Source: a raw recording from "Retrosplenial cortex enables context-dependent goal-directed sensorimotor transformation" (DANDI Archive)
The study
Thirsty head-fixed mice learn to lick for water within 1 s of a 3 ms deflection of one whisker, but only while one of two background noises plays (they alternate every 20 trials); licking after a 10 ms tone is always rewarded. The authors ask how context changes the flow of cortical activity from sensation to movement.

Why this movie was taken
It is one of many session recordings, not chosen for what it shows. Awake mouse PB175, left dorsal cortex through the cleared skull, widefield; single cells are not resolved. jRGECO1a (line inferred): brighter means more population calcium, but blood volume also alters brightness. One dF/F panel, -2.6% (black) to +6.9% (white), each pixel's 25th percentile subtracted; no haemodynamic, motion or bleaching correction. Anterior right, lateral up, midline at bottom; the top right corner is outside the brain and can flicker. 200 frames, 0-29.85 s, 15 raw frames averaged each (about 0.15 s); pixels 27.8 µm. Brown noise (whisker not rewarded): whisker deflection at 2.9 s, no-stimulus trials at 13.6 and 24.9 s, no lick response in any; other movements are not listed. Approximate positions (x, y %): whisker S1 (36,42), whisker S2 (34,26), auditory (26,18), tongue/jaw S1 (61,41), tongue/jaw M1 (74,52), anterolateral motor (80,66), whisker M1/M2 (70,81), retrosplenial (43,90).

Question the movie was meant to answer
Does cortical fluorescence change around an unrewarded whisker deflection and at other times, and if so where and when?

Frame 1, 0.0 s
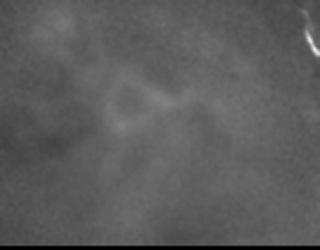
The dorsal cortex of this awake mouse is in a low, fairly even state of activity, with most areas only slightly above their own 25th-percentile baseline. Each pixel pools jRGECO1a calcium from many neurons and their processes, so it reports population activity, mixed with some blood-volume change.

In other work, a whisker deflection travels through brainstem and thalamus to whisker S1, and within tens of milliseconds to whisker S2 and whisker motor cortex. In trained mice, licking additionally engages anterolateral and tongue/jaw motor areas. Here brown noise signals that the whisker carries no reward, so the coming deflection tests how far the sensory signal spreads when no lick follows. At about 0.15 s per frame, early steps between areas will merge.

Before the stimulus, activity is not perfectly uniform. A weak rim of higher signal borders the whisker S1 region and extends toward tongue/jaw S1, another patch lies posterolateral to auditory cortex, and posterior cortex, probably visual, is slightly lower. These are probably spontaneous fluctuations or the tail of earlier movement, although uncorrected blood volume could contribute. No motor area stands out, so the frame gives no sign of strong frontal engagement.

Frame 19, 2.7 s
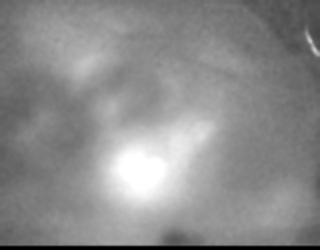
Limb and trunk somatosensory cortex fires a strong burst just before the whisker deflection, so the stimulus cannot be its cause. Between 2.4 and 2.7 s, calcium signal jumps from about +2.5% past the top of the scale in a focus medial to whisker S1, with an arm running anterolaterally toward tongue/jaw S1. On standard maps this is roughly hindlimb/trunk S1 with forelimb S1. The likeliest source is a spontaneous body or limb movement, through touch and proprioceptive feedback plus motor-related input, but no movement record confirms it. The rise within 0.3 s is too large and focal for blood volume alone.

The same territory had already burst to almost +5% at 0.3 s and faded by 0.6 s, as tongue/jaw S1 and cortex lateral to it rose to a moderate plateau, possibly with an orofacial movement. A patch posterolateral to auditory cortex jumped to about +4% at 2.0 s. Now most of the cortex is moderately raised, tongue/jaw S1 included, as in arousal or movement, while whisker S1 holds only a small focus. The deflection will therefore land on an already active cortex.

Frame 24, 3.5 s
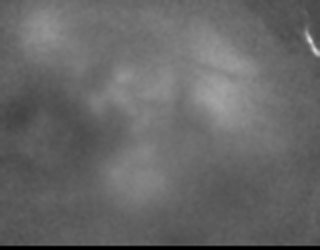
Limb and trunk S1 ends its burst around the whisker deflection, with little sign that the deflection drives a widespread response. The focus stays above the scale through 3.0 s, when its forelimb arm peaks, then falls to about +3% by 3.3 s. jRGECO1a signal takes about 0.4 s to halve in mouse visual cortex (PMC4846379), so firing probably stopped abruptly, perhaps as a movement ended. A medial frontal patch and the general elevation, both already present before the stimulus, fade too.

Whisker S1 and S2 both rise by roughly 0.7% at 3.0 s, and the whisker S1 focus sharpens. That timing fits a small sensory response, but the rise only restores the level whisker S1 held at 2.7 s, so one trial cannot settle it. Whisker motor cortex falls throughout, with no distinct rise.

Tongue/jaw S1, also raised at 2.7 s, dips to +2.5% at 3.2 s and regains about +3.2% by 3.5 s. It stands out mainly because its surroundings fade, so it was active with limb S1 and outlasted it; an orofacial movement without a scored lick is possible. Weak foci between whisker S1 and S2 could reflect late activity or self-generated whisking.

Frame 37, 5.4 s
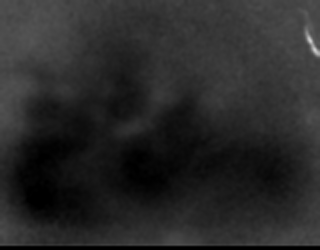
The cortex swings twice from a moderately active to a suppressed state, with a rebound between, starting about 0.7 s after the deflection and with no new stimulus. Calcium signal falls first along retrosplenial cortex from 3.6 s; tongue/jaw S1 drops at 3.9 s, and by 4.1 s the loss takes in limb, medial frontal and medial whisker S1 cortex. The rebound opens with a sharp focal burst at 4.4 s, when cortex between whisker and tongue/jaw S1 leaps from +1.5% to above +4% and is already half gone at 4.5 s. Posterior cortex, probably visual, then peaks by 4.8 s, as tongue/jaw S1 and cortex lateral to it rise again while limb S1 stays low. The retrosplenial strip dims first again at 5.1 s, and by 5.4 s posteromedial, limb S1 and medial frontal cortex have dropped well below baseline, while lateral cortex is less affected.

This repeated sequence resembles the slow, shared silent periods of quiet wakefulness, so firing probably paused across many areas. The focal burst and the final single-step drop are too fast for blood volume alone, though delayed vascular dimming or motion could deepen the trough. Tongue/jaw S1's recurrence weakens any link to the whisker stimulus.

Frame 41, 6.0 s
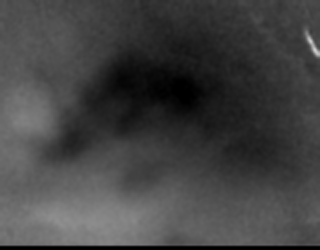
The silent period now sweeps across the cortex, with posteromedial areas leaving it while frontal and lateral areas are still entering. By 5.6 s retrosplenial and posteromedial cortex have rebounded and limb S1 has partly refilled, while posterior cortex, probably visual, is still slightly below baseline, a trough covers whisker S1/S2 and frontal motor cortex stays low. At 5.7 s activity dips again more broadly. Limb S1, frontal motor cortex and the posterior border of whisker S1 fall below the scale, sparing an island between whisker and tongue/jaw S1. By 5.8 s that island and all of tongue/jaw S1 are silenced too, to an unknown depth because signal leaves the bottom of the scale. Recovery is then abrupt: by 6.0 s limb and frontal areas have largely refilled, leaving a trough from behind whisker S1 through S2 to lateral tongue/jaw S1.

Lateral cortex is therefore delayed rather than spared. A staggered pause in firing, ended by renewed recurrent and thalamic drive, probably explains this. The recovery within about 0.15 s is too fast for blood volume alone, though motion remains possible.

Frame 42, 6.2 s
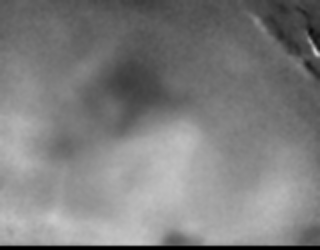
The cortex swings from its silent period into a widely active state within about 0.15 s, most strongly in medial areas. Limb S1, medial frontal cortex and the retrosplenial margin all reach roughly +4% together; limb S1 climbs from near baseline, and its activity forms a wedge reaching toward tongue/jaw S1. Tongue/jaw S1, among the most silenced areas at 6.0 s, is also back above baseline. The trough has shrunk to a patch between whisker S1 and S2, with a weaker remnant behind whisker S1, so whisker cortex lags.

This extends the medial-first recovery described at 6.0 s and overshoots the starting level, as when a paused network resumes firing together. The limb S1 wedge resembles the 2.7 s burst, so a movement or arousal may have triggered the restart. Sharp paired edges at the anterolateral brain border, the strongest of the movie so far, hint at motion, which could inflate the field-wide part of the rise, but less likely its areal pattern. No stimulus occurred here.

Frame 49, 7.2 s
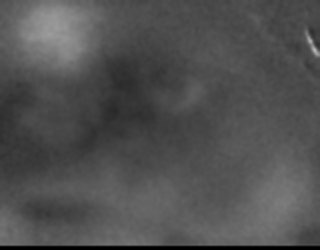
The cortex drops out of its shared active state, and activity breaks up into local patches. Limb S1 shrinks to a central focus by 6.3 s and falls from about +4% to near baseline by 6.6 s, with medial areas fading alongside, so the restart was a short burst rather than lasting arousal. Whisker cortex does more than lag: the trough between whisker S1 and S2 deepens at 6.5 s, breaks up only by 6.9 s and partly returns by 7.2 s.

Posterior cortex, probably visual, stays active longer, its focus shifting anterolaterally from 6.5 to 6.9 s. As it fades, a separate patch posterolateral to auditory cortex appears at 7.0 s and reaches about +3%, while retrosplenial and medial frontal cortex briefly return to about +2%. This could be a wave through connected areas or independent bursts. Brief foci of about +2% flash between whisker S2 and tongue/jaw S1 at 6.5 and 6.9 s. With no stimulus, spontaneous activity is likeliest; such focal, rapid shifts argue against blood volume alone.

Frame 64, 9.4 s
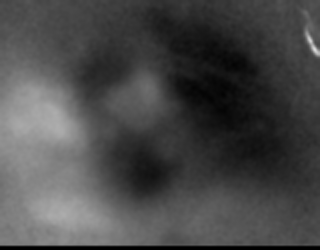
The cortex splits into opposed states: sensorimotor areas fall silent while posterior cortex, probably visual, becomes more active. The patch posterolateral to auditory cortex fades by 8.0 s, as a brief trough of about −2% opens between whisker and tongue/jaw S1 at 7.8 s. By 8.4 s foci appear behind whisker S1/S2, between whisker and tongue/jaw S1, and in tongue/jaw S1, perhaps with whisking or orofacial movement. By 8.7 s the anterior foci are gone while whisker cortex stays active.

From 8.9 s a trough spans tongue/jaw S1, anterior motor areas and limb S1 as a posterior patch brightens. A sharp burst interrupts it at 9.2 s: cortex between whisker and tongue/jaw S1 leaps to almost +5% and tongue/jaw S1 is briefly active, while limb S1 stays silent. Within 0.15 s the trough closes again. At 9.4 s tongue/jaw and limb S1 are near −2%, an island near whisker S1 outlasts the burst, and posterior cortex reaches about +3.5%. Unlike the earlier retrosplenial-first pauses, this one leaves medial frontal cortex near baseline.

Regional pauses in firing, with independent posterior drive, probably explain this. Blood volume or motion, suggested by vessel-like streaks, may deepen the trough but cannot easily make so brief a burst.

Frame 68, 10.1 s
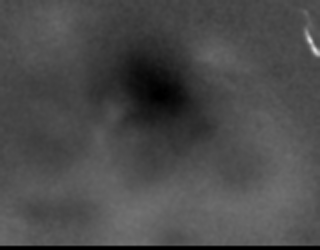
The regional pause ends as it moves back through sensorimotor cortex, and the opposition between sensorimotor and posterior cortex collapses. By 9.6 s the island near whisker S1 is silenced too, so it was delayed rather than spared, as at 5.8 s. The trough then joins whisker, limb and tongue/jaw S1 with anterior motor areas. Anterior and lateral cortex recover substantially by 9.8 s and limb S1 by 10.1 s. The remaining core lies between whisker and tongue/jaw S1, with its posterior edge at whisker S1, where a small patch refills from 9.9 s. The last cortex to enter the pause is thus the last to leave, which suggests a travelling silent period.

Posterior cortex, probably visual, concentrates into a focus of about +4% at 9.6 s, then loses most of it by 9.9 s. Its drive seems to have stopped as sensorimotor firing returned, but one episode cannot link the two. Recovery to near baseline, without the 6.2 s overshoot, suggests no arousal burst. Blood volume may deepen the persistent core, but less easily explains the rapid frontal recovery.

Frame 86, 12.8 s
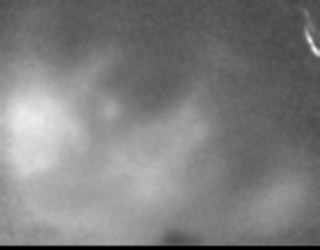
Posterior cortex, probably visual, flips from a regional pause into a strong burst after medial cortex has begun to fire. First the sensorimotor pause ends: limb S1 leaps from baseline to about +2.5% at 10.2 s in a small focus, tongue/jaw S1 and cortex lateral to it reach +2% by 10.4 s, and the silent core between whisker and tongue/jaw S1 refills and holds a small focus by 10.5 s. Reversal within about 0.4 s means blood volume contributed less there than the 10.1 s note allowed.

A posterior trough is clear by 10.9 s, deepens to about −1.4% at 11.3 s, eases at 11.8 s and returns to roughly −1.5% at 12.3 s, while tongue/jaw S1 and the patch posterolateral to auditory cortex are raised. This reverses the 9.4 s opposition, so the two territories can pause separately.

Tongue/jaw S1 peaks at 12.5 s; limb S1, retrosplenial and medial frontal cortex rise together at 12.6 s; and posterior cortex overtakes them at 12.8 s, reaching almost +6%. The medial pattern recalls 6.2 s: synchronous resumption of firing, perhaps driven by arousal or movement. Nothing was delivered, and the no-stimulus trial is still 0.8 s away. A rise this fast and regional is mostly neuronal.

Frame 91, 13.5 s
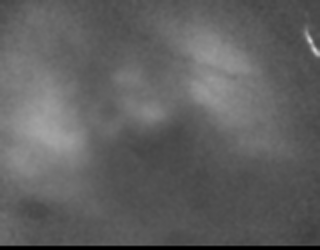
Activity shifts from medial to anterolateral cortex as the synchronous burst breaks up. Medial frontal cortex loses its signal first, mostly by 12.9 s. Limb S1 falls from about +4% to near baseline by 13.3 s, while posterior cortex, probably visual, declines more slowly to about +3.5%, its focus contracting toward its anterior edge. The medial recruitment was therefore brief, like the 6.2 s burst, which argues against sustained arousal.

Tongue/jaw S1 and cortex lateral to it rise from 13.1 s to about +3%, as one zone probably crossed by a vessel. Small foci appear beside whisker S1 and S2. Whisking or orofacial movement could drive both, though no movement record confirms it. Tongue/jaw S1 was also active at 12.5 s, just before limb S1, so this is a second orofacial peak after the limb burst rather than evidence of a fixed limb-to-orofacial order. It comes before the no-stimulus trial, further supporting a non-whisker origin.

Retrosplenial cortex darkens locally at 13.5 s. Earlier pauses began there, but one frame cannot establish another.

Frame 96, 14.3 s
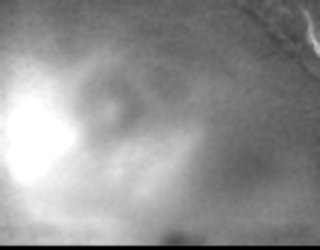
Posterior cortex, probably visual, fires its strongest burst of the movie so far, with limb S1 and retrosplenial cortex recruited alongside. Nothing was delivered at the 13.6 s no-stimulus trial, so this is internally or movement-driven.

First the earlier activity dies away: tongue/jaw S1 and posterior cortex fade by 13.8 s, leaving a brief focus between whisker and tongue/jaw S1, and by 14.0 s the cortex is fairly even. The retrosplenial darkening of 13.5 s had gone by 13.7 s, so no pause developed. At 14.1 s posterior cortex and the limb S1 wedge rise together; by 14.3 s posterior cortex exceeds the scale while the wedge grows less. Whisker S1 keeps only a small focus, and tongue/jaw M1 and anterolateral motor cortex stay low, consistent with no lick.

Sharp edges at the anterolateral brain border appear with the rise, as at 6.2 s, suggesting a body movement with arousal. Motion may add some signal, but a shift alone hardly explains so large and regional a burst; a visual cause remains possible.

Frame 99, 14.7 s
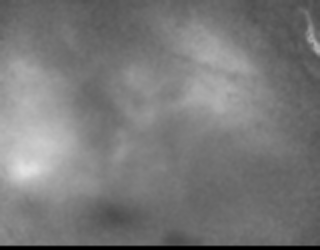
The limb S1 part of the burst ends within about 0.3 s, while posterior cortex declines more slowly and tongue/jaw S1 with the cortex lateral to it becomes active. Posterior cortex, probably visual, splits into two cores by 14.4 s, both still near the top of the scale, and by 14.7 s holds a posteromedial focus near +6%. The limb S1 wedge has lost its form by 14.6 s, leaving a diffuse +2%. That fall is close to the fastest that jRGECO1a decay allows, so firing probably stopped abruptly there, although fading edges at the anterolateral border hint that motion had inflated the peak. Posterior firing probably persists at a lower rate.

Tongue/jaw S1 begins rising at 14.6 s as the wedge disappears, reaching roughly +3.5% by 14.7 s, again probably crossed by a vessel. This could be an orofacial movement following a body movement, or spread within somatosensory cortex; with no whisker input it is not specific to one.

Weak foci anterior to whisker S1 could accompany whisking, while the whisker S1 focus fades. Retrosplenial cortex dips to about baseline; the similar dip at 13.5 s led to no pause.

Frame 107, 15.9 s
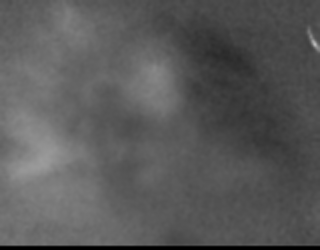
Tongue/jaw S1 and the cortex lateral to it stay active for almost a second, then fall into a regional pause. They peak at nearly +5% at 15.0 s, one of their strongest bursts, dip at 15.3 s, rebound to about +4% at 15.5 s, drop to about +1% by 15.8 s and reach roughly −1% laterally by 15.9 s, with the trough extending toward tongue/jaw M1. Sustained orofacial movement that then stopped probably explains this; a lick after the 1 s response window cannot be excluded.

Foci shift within and anterior to whisker S1, and at 15.2 s a band joins them to tongue/jaw S1, perhaps through accompanying whisking. As tongue/jaw S1 collapses at 15.6 s, limb S1 holds a brief, weak focus. As the pause deepens, cortex between whisker and tongue/jaw S1 rises again to about +2%, as did the island in earlier pauses; there it was delayed, not spared. Posterior cortex, probably visual, declines gradually to about +3%.

The retrosplenial dip vanished by 14.8 s, so it again preceded no immediate pause. Silencing probably drives the lateral loss, but vasodilation after prolonged activity could deepen it.

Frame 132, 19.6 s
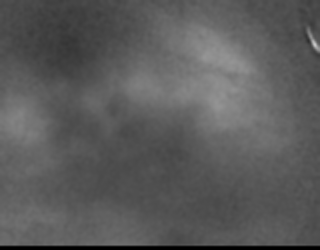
Sensorimotor cortex cycles through pauses and bursts, ending with tongue/jaw S1 active again. The lateral pause lifts by 16.4 s, too soon for lasting vasodilation to be its main cause, but a second brief pause at 16.7 s takes in tongue/jaw S1 and the island between it and whisker S1, which had stayed active in the first. The island is thus again delayed rather than spared. By 17.1 s scattered foci surround whisker S1 and tongue/jaw S1 recovers to about +2%, possibly with whisking or orofacial movement.

From 17.4 to 17.7 s the limb S1 wedge and two posterior foci are active, and sharp edges at the anterolateral brain border again suggest body movement. By 18.5 s the wedge is gone. Activity then builds between whisker and tongue/jaw S1 and spreads laterally to the interval's largest burst, about +4% in tongue/jaw S1 at 18.8 s, before retreating toward whisker S1 by 19.2 s. A posterior trough at 18.5 s reverses into a focus by 19.1 s.

Now tongue/jaw S1 and cortex lateral to it reach almost +3%, limb S1 is quiet, and cortex around the auditory area dips just below baseline. Tongue/jaw S1 is active both before and after the limb wedge, so neither leads consistently. Nothing was delivered; spontaneous movement remains likeliest.

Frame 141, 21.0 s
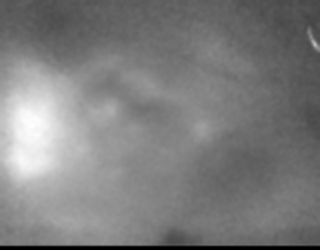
Posterior cortex, probably visual, again flips from a regional pause into a strong burst, this time after sensorimotor cortex has restarted. Retrosplenial cortex dips at 19.8 s and rebounds by 20.1 s, as tongue/jaw S1 fades and the posterior focus becomes a trough of about −1.5%. By 20.6 s tongue/jaw S1 reactivates with a small focus near whisker S1/S2; by 20.7 s limb S1 and medial frontal cortex join while posterior cortex stays low. At 20.9 s whisker S1 reaches about +3.4% together with limb S1, close to its level at the deflection although no whisker was moved by the experimenter. Posterior signal then climbs almost to the top of the scale by 21.0 s, as tongue/jaw and limb S1 settle to a moderate level.

Tongue/jaw S1 leads limb S1 here. Movement with arousal, perhaps including whisking, followed by synchronous resumption of posterior firing, would fit, but spread between areas or a visual input remains possible. The rise is too fast and regional for blood volume alone, though motion could add to it.

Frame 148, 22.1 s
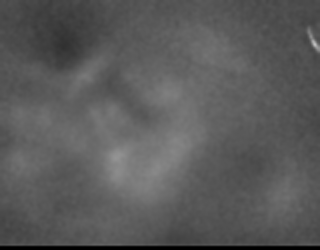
Sensorimotor activity moves from the orofacial territory back to limb S1 as the posterior burst dies away. Posterior cortex, probably visual, falls to about +4% at 21.3 s and is still about +1.4% at 21.9 s. Its strongest firing probably stopped early, with jRGECO1a decay or waning firing leaving a tail.

Medial frontal and limb S1 sink to about baseline at 21.3–21.6 s, without a pause, while tongue/jaw S1 stays near +2.5% and cortex between it and whisker S1 becomes active. By 21.9 s a brief focus of about +2% sits in whisker S1. At 22.1 s activity lies medial to it, and a limb S1 wedge of about +2% returns. This could be whisking and orofacial movement followed by body movement, or local spread through connected somatosensory maps.

Because no deflection occurred, whisker S1 clearly makes such foci spontaneously, which weakens any stimulus reading of the 3.0 s focus. Cortex around and behind the auditory area stays near −0.5%; blood volume could contribute to this slower dimming.

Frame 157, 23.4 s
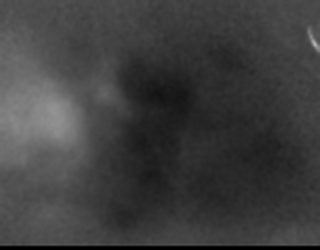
A silent period begins in posteromedial cortex, then appears across sensorimotor cortex as posterior cortex restarts. First, limb S1 fades by 22.2 s as a focus appears between whisker and tongue/jaw S1. Tongue/jaw S1 and cortex lateral to it then rise to about +3% by 22.8 s, repeating the limb-then-orofacial order, perhaps with movement.

Meanwhile, a posteromedial pocket dims from 22.5 s and falls below the scale by 22.9 s, with a transient retrosplenial arm at 22.8 s. Posterior cortex, probably visual, refills from its lateral side at 23.1 s and reaches nearly +3% by 23.4 s. By then limb S1, tongue/jaw S1 and frontal motor areas are below baseline. The usual island between whisker and tongue/jaw S1 is now near −2%, while a faint focus persists at the posterior edge of whisker S1.

This resembles the retrosplenial-first pauses around 5–6 s, probably a travelling pause in firing, although separate regional pauses are possible. The pocket's reversal within 0.5 s is too fast for blood volume alone.

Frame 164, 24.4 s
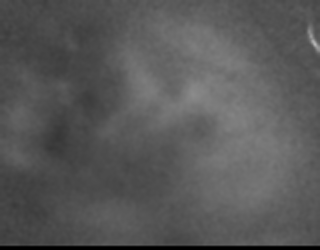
The silent period reaches its deepest point in frontal motor cortex, then gives way to a staggered restart, medial first and frontal last. At 23.6 s a round territory around anterolateral motor cortex falls below the scale, as does a smaller core between whisker and tongue/jaw S1, while limb S1 is already refilling. Posterior cortex, probably visual, drops from almost +3% at 23.4 s to near the bottom of the scale by 23.7 s. It therefore restarted only briefly and entered a second pause, so a single travelling pause, favoured at 23.4 s, is too simple.

Meanwhile activity appears to pass anteriorly along retrosplenial cortex and into limb S1, which peaks at about +1.4% by 23.9 s, perhaps seeding recovery, but it fades to baseline by 24.2 s. Frontal cortex refills as limb S1 fades, and by 24.4 s it is near +1.5%, with tongue/jaw S1 near +2% and the whisker S1 margin raised. Renewed recurrent and thalamic drive, perhaps with movement, probably explains this; motor cortex activity alone does not indicate a lick. A retrosplenial pocket blacks out only at 24.3 s, too briefly for blood volume alone. The next no-stimulus trial has not started.

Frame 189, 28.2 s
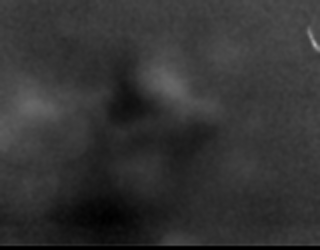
Sensorimotor cortex cycles through bursts and regional pauses, ending with whisker S1, limb S1 and retrosplenial cortex suppressed together. Tongue/jaw S1 peaks at about +3% at 24.6–24.8 s, before the 24.9 s no-stimulus trial. Just after it, cortex bordering whisker S1/S2 is in a trough while posterior cortex, probably visual, is active. At 25.4 s cortex between whisker and tongue/jaw S1 bursts to almost +3% as a pocket behind whisker S1 falls toward −2%. By 25.7 s posterior cortex has dimmed too. With nothing delivered, these shifts are internally or movement-driven.

The strongest burst comes at 26.3 s, when tongue/jaw S1 reaches +3.5% with the cortex between it and whisker S1; at 26.4 s activity passes to whisker S1/S2 and forelimb S1, perhaps with orofacial, whisker and limb movement. Tongue/jaw S1 and frontal cortex are then suppressed by 26.9 s, rebound at 27.0 s, and pause again from 27.3 s, deepest at 27.9 s. By 28.2 s the island between whisker and tongue/jaw S1 has rebounded from below −2% to about +1%, as retrosplenial cortex falls to the bottom of the scale. The island now recovers before whisker S1, so its earlier delay is not fixed. Staggered pauses in firing probably explain this; that rapid rebound argues against blood volume alone.

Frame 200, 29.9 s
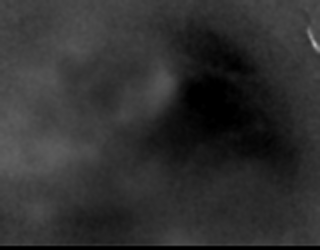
Sensorimotor cortex restarts briefly in limb S1, then tongue/jaw S1 becomes active and falls into one of the movie's deepest regional pauses. At 28.4 s the pause closes over frontal, tongue/jaw, whisker and retrosplenial cortex, sparing limb S1; the island between whisker and tongue/jaw S1 is silenced again, so its 28.2 s recovery was only transient. At 28.5 s limb S1 and neighbouring medial cortex become modestly active and retrosplenial cortex rebounds. Tongue/jaw S1 and cortex lateral to it reach about +2% by 29.1 s. Activity then shifts toward whisker S1 at 29.3 s and a forelimb S1 wedge by 29.6 s, perhaps with successive orofacial, whisker and body movements.

By 29.9 s tongue/jaw S1 falls to the bottom of the scale, with the trough reaching tongue/jaw M1, while the island is weakly active. A local stop in firing probably dominates; vessel-like streaks suggest that dilation or motion deepens it, and mean signal over the last 5 s is about 1% lower than over the first 10 s, perhaps through bleaching or lower arousal.

Across the movie, such spontaneous swings dwarf any possible response to the single deflection, so a small whisker response is neither shown nor excluded.

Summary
Dorsal cortex in this awake mouse is a set of connected sensory, motor and association areas whose populations fire in bursts and pause together or separately. jRGECO1a reports this as pooled calcium, mixed with some blood-volume change. A calcium-insensitive tdTomato recording from another mouse shows smooth drifts and vessel lines but no such focal bursts, so the areal patterns are probably neuronal.

Limb/trunk S1 burst at 0.3 s and, more strongly, at 2.5–3.2 s, beginning before the deflection; tongue/jaw S1 was raised with it and outlasted it. Low-activity periods crossed much of cortex at 3.6–4.2 and 5.4–6.0 s and ended in a medial restart at 6.2 s. From 8.9 to 9.8 s sensorimotor cortex was suppressed while posterior cortex, probably visual, was active. Single-step bursts between whisker and tongue/jaw S1 broke the low periods at 4.4 and 9.2 s. Strong posterior bursts came at 12.8, 14.3 and 21.0 s, all with limb S1. Tongue/jaw S1 was most active at 14.7–15.5, 18.8, 24.7 and 26.3 s. Staggered pauses ran from 22.9 to 24.3 s and from 26.7 s to the end. Spontaneous activity, movement and arousal probably drove most of this, but no movement record assigns the causes.

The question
Partly. Fluorescence clearly changes at other times: posterior and medial bursts (6.2, 12.8, 14.3, 21.0 s), tongue/jaw S1 activity (15.0, 18.8, 26.3 s) and pauses (5.4–6.0, 9.4, 23.6, 29.9 s) are plain. Around the deflection at 2.9 s, the largest change is the limb S1 burst, which began earlier and so was not caused by it. Whisker S1 and S2 rise by about 0.7% at 3.0 s, only back to their 2.7 s level, and whisker S1 reaches nearly the same height without a stimulus (14.3, 20.9 s). Whisker motor cortex shows no rise. In another recording of this mouse, a rewarded deflection followed by a lick raised whisker S1 by about 3% in the same step, though movement may contribute there. One trial with 0.15 s averaging therefore neither shows nor excludes a small response; context effects need many trials in both noises.

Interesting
1. Limb S1 and tongue/jaw S1 bursts often come within a second of each other, but neither reliably leads: tongue/jaw peaks precede limb peaks (12.5 to 12.8, 20.7 to 20.9 s) about as often as they follow (14.3 to 15.0, 22.1 to 22.7 s), and no more often than chance. A shared cause, such as movement bouts or arousal, is likelier than a fixed sequence. Body and face video would test this.

2. Posterior cortex can flip from a trough to a strong burst within about 1 s (12.3 to 12.8, 20.1 to 21.0 s), which could be rebound firing, arousal or visual input. The flip is clear, its cause unknown; both times limb S1 rose just before. Pupil tracking, darkness and recordings in posterior cortex and visual thalamus would help.

3. Pauses are staggered, and cortex between whisker and tongue/jaw S1 is sometimes delayed (5.8, 9.6, 16.7 s), sometimes not (23.4, 28.2 s), and can burst within or between pauses (4.4, 9.2 s). A travelling silent state is possible, with moderate confidence. Electrodes across these areas, with haemodynamic, motion and bleaching correction, would separate firing pauses from vascular dimming and from the slow fall of about 1% across the clip.

